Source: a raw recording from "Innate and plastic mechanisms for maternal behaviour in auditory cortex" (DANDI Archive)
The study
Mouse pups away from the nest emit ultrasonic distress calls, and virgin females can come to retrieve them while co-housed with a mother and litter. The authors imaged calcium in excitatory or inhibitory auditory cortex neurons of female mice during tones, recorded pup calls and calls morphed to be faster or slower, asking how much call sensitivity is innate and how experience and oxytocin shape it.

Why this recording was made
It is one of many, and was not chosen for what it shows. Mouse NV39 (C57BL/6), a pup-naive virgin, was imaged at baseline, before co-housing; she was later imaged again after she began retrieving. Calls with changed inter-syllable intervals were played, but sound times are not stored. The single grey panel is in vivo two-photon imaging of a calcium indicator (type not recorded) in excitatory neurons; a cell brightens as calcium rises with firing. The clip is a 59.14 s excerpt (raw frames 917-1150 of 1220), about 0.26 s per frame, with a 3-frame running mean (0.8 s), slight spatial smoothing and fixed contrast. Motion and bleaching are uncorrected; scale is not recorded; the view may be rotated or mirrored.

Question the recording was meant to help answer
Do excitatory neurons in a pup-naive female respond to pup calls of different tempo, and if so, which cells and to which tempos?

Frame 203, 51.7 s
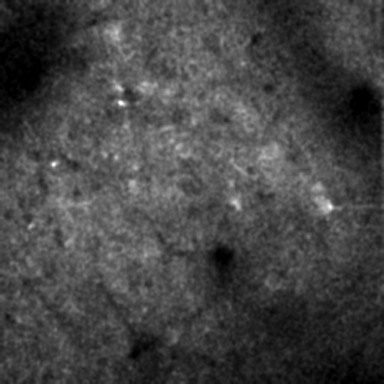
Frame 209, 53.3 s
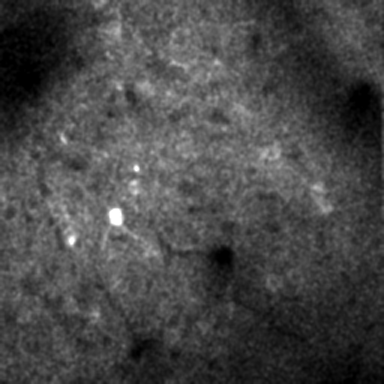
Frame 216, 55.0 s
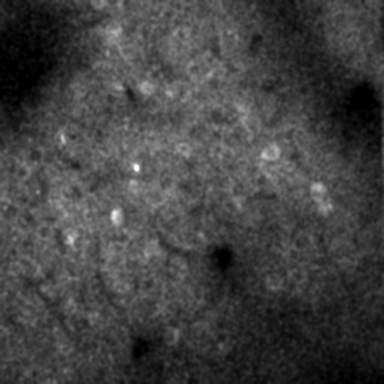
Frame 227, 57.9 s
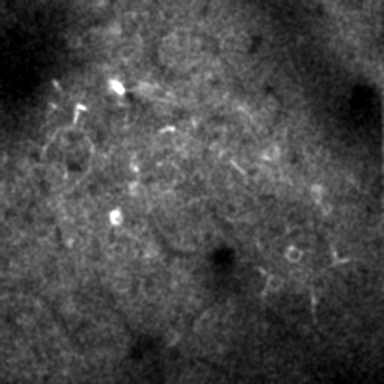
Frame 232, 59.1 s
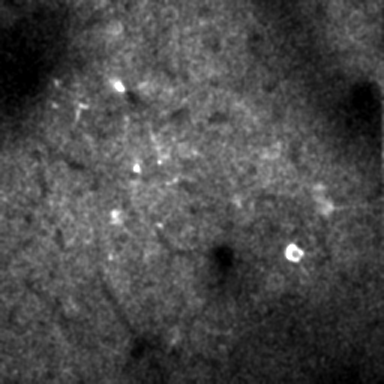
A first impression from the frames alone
Branches around one neuron brighten before its soma and fade as the soma climbs. Seen: several short segments around this soma are faint at 57.3 s and clear at 57.9 s, while the soma is only a weak ring. By 59.1 s the segments are mostly gone and the ring is at the contrast limit. Known: back-propagating spikes would light soma and dendrites almost together, and the soma usually stays bright longer. Inference: the order fits dendritic or presynaptic activity leading to a somatic burst. The first burst, near 21.8 s, showed no such branches, so the two bursts may have had different origins. The owner of the branches is unknown.

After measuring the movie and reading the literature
Branches flash before a neuron, probably not its own
Short branches around one mouse auditory cortex neuron once brightened just before it did, but in two of three clear branch flashes that neuron stayed silent, and it once fired without them, so they probably belong to a different neuron.

The test that would settle who owns these branches, tracing them in depth, cannot be run on a single plane. What follows is seen in one neuron; ownership and cause are inferred.

The first reader saw the order correctly. The segments rise from frame 225, E and S peak at 227 and most fade by 232, while the soma climbs steeply at 228-230. Undoing the three-frame mean keeps this order, so averaging did not create it, but a small somatic rise at frame 225 may coincide with the branches. Clipping hides the soma's true height from frame 229, not its onset. The clip ends before the soma decays. Steady registration and neighbouring rings make a focus shift unlikely.

The proposed meaning is that dendritic or presynaptic activity led the neuron to burst. It happened in one of two bursts, and shifting the event times gives such an order by chance 17% of the time. In two of three clear branch events the soma was silent. At main frame 61 the same segments light (0 of 380 shifted templates as high) while the soma reaches 46 units, against about 750 if it scaled with the branches. The second, in another recording of the same field, is weaker: two of seven segments clear, 4 of 380 shifted templates as high. Conversely, in the first burst the soma reached 894 units and the branches at most 26, against 179 expected. In the second burst the branches dimmed while the soma was past the contrast limit. One process that does leave the soma brightens with the soma, not with the branches; a second that I first accepted failed a rotated control.

Some measurements point the other way. At frame 34 branches and soma rise together, though the whole field was active. Segments correlate only modestly, and one also lights alone, so they may not be a single cell. The apparent convergence on a hidden parent rests on faint links whose trace shows no rise. In the second recording a neighbouring ring cell brightens just after the branches, but it is flat in the main movie.

I conclude that another neuron's neurites, active in the same field-wide event (sites rising from 1 to about 10), are the likeliest source, about 80%. Overlapping neurites are a recognised source of misread signals (PMC8815790; PMC6974354). Sound drive is untested because sound times are missing. The source paper could not be opened. This is a real sequence with a probable ordinary explanation; nothing beyond the example is new.

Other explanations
- This neuron's own dendrites, with a dendritic event leading to the burst (about 10%). For: order, surrounding layout, frame 34 coincidence, possible simultaneous small rise at 225. Against: soma silent in 2 of 3 clear branch events, and no branch signal in 1 of 2 bursts. Dendrite-only and soma-only events do exist, so this is not excluded.
- Axons presynaptic to this soma (about 5%). For: order. Against: 2 branch events with no somatic response. Not testable without anatomy.
- Neurites of the ring cell at 274,282 (about 4%). For: SW segments flank it, and in rec_15980981 it rises with or just after the branches (1.9 to 4.7 SD, frames 172-176). Against: in the main movie it never exceeds 2.2 SD, including frames 61 and 227.
- Motion, depth shift or display (about 1%). Steady registration and neighbouring rings; same shapes at other times.
- A shared sound drive is compatible with the leading explanation but untested: sound times are not stored.

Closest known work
Nearest: PMC8815790 (passages opened): false transients in a neuron's two-photon trace come from neighbouring cells, axons and dendrites, recognised by a spatial profile that does not match the neuron. Same: another source's neurites next to a soma. Differs: there they contaminate the trace; here they are resolved beside it. Nothing is left as new except this single example.
- PMC6974354 (passages opened): overlapping neurites of other cells can mimic local dendritic signals; most compartment-specific events are proximal ones that are not detected distally.
- PMC6821494 (passages opened): soma and long dendrites imaged together; most dendritic transients coincide with global events.
- PMC6664352 (passages opened): neuropil contamination of somatic signals.

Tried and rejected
- A second own process (NE), claimed in my first draft, did not stand out clearly from other directions in the rotated control: dropped.
- Undoing the running mean: too noisy for the first somatic rise.
- Frame 34 (18 of 380) and rec_15980981 frame 148 (14 of 380) as clear branch events: not specific.
- First ring-cell coordinates were about 8 px off; remeasured in checks. A check printed no numbers.
- rec_15980990: aligned, but at a different depth.

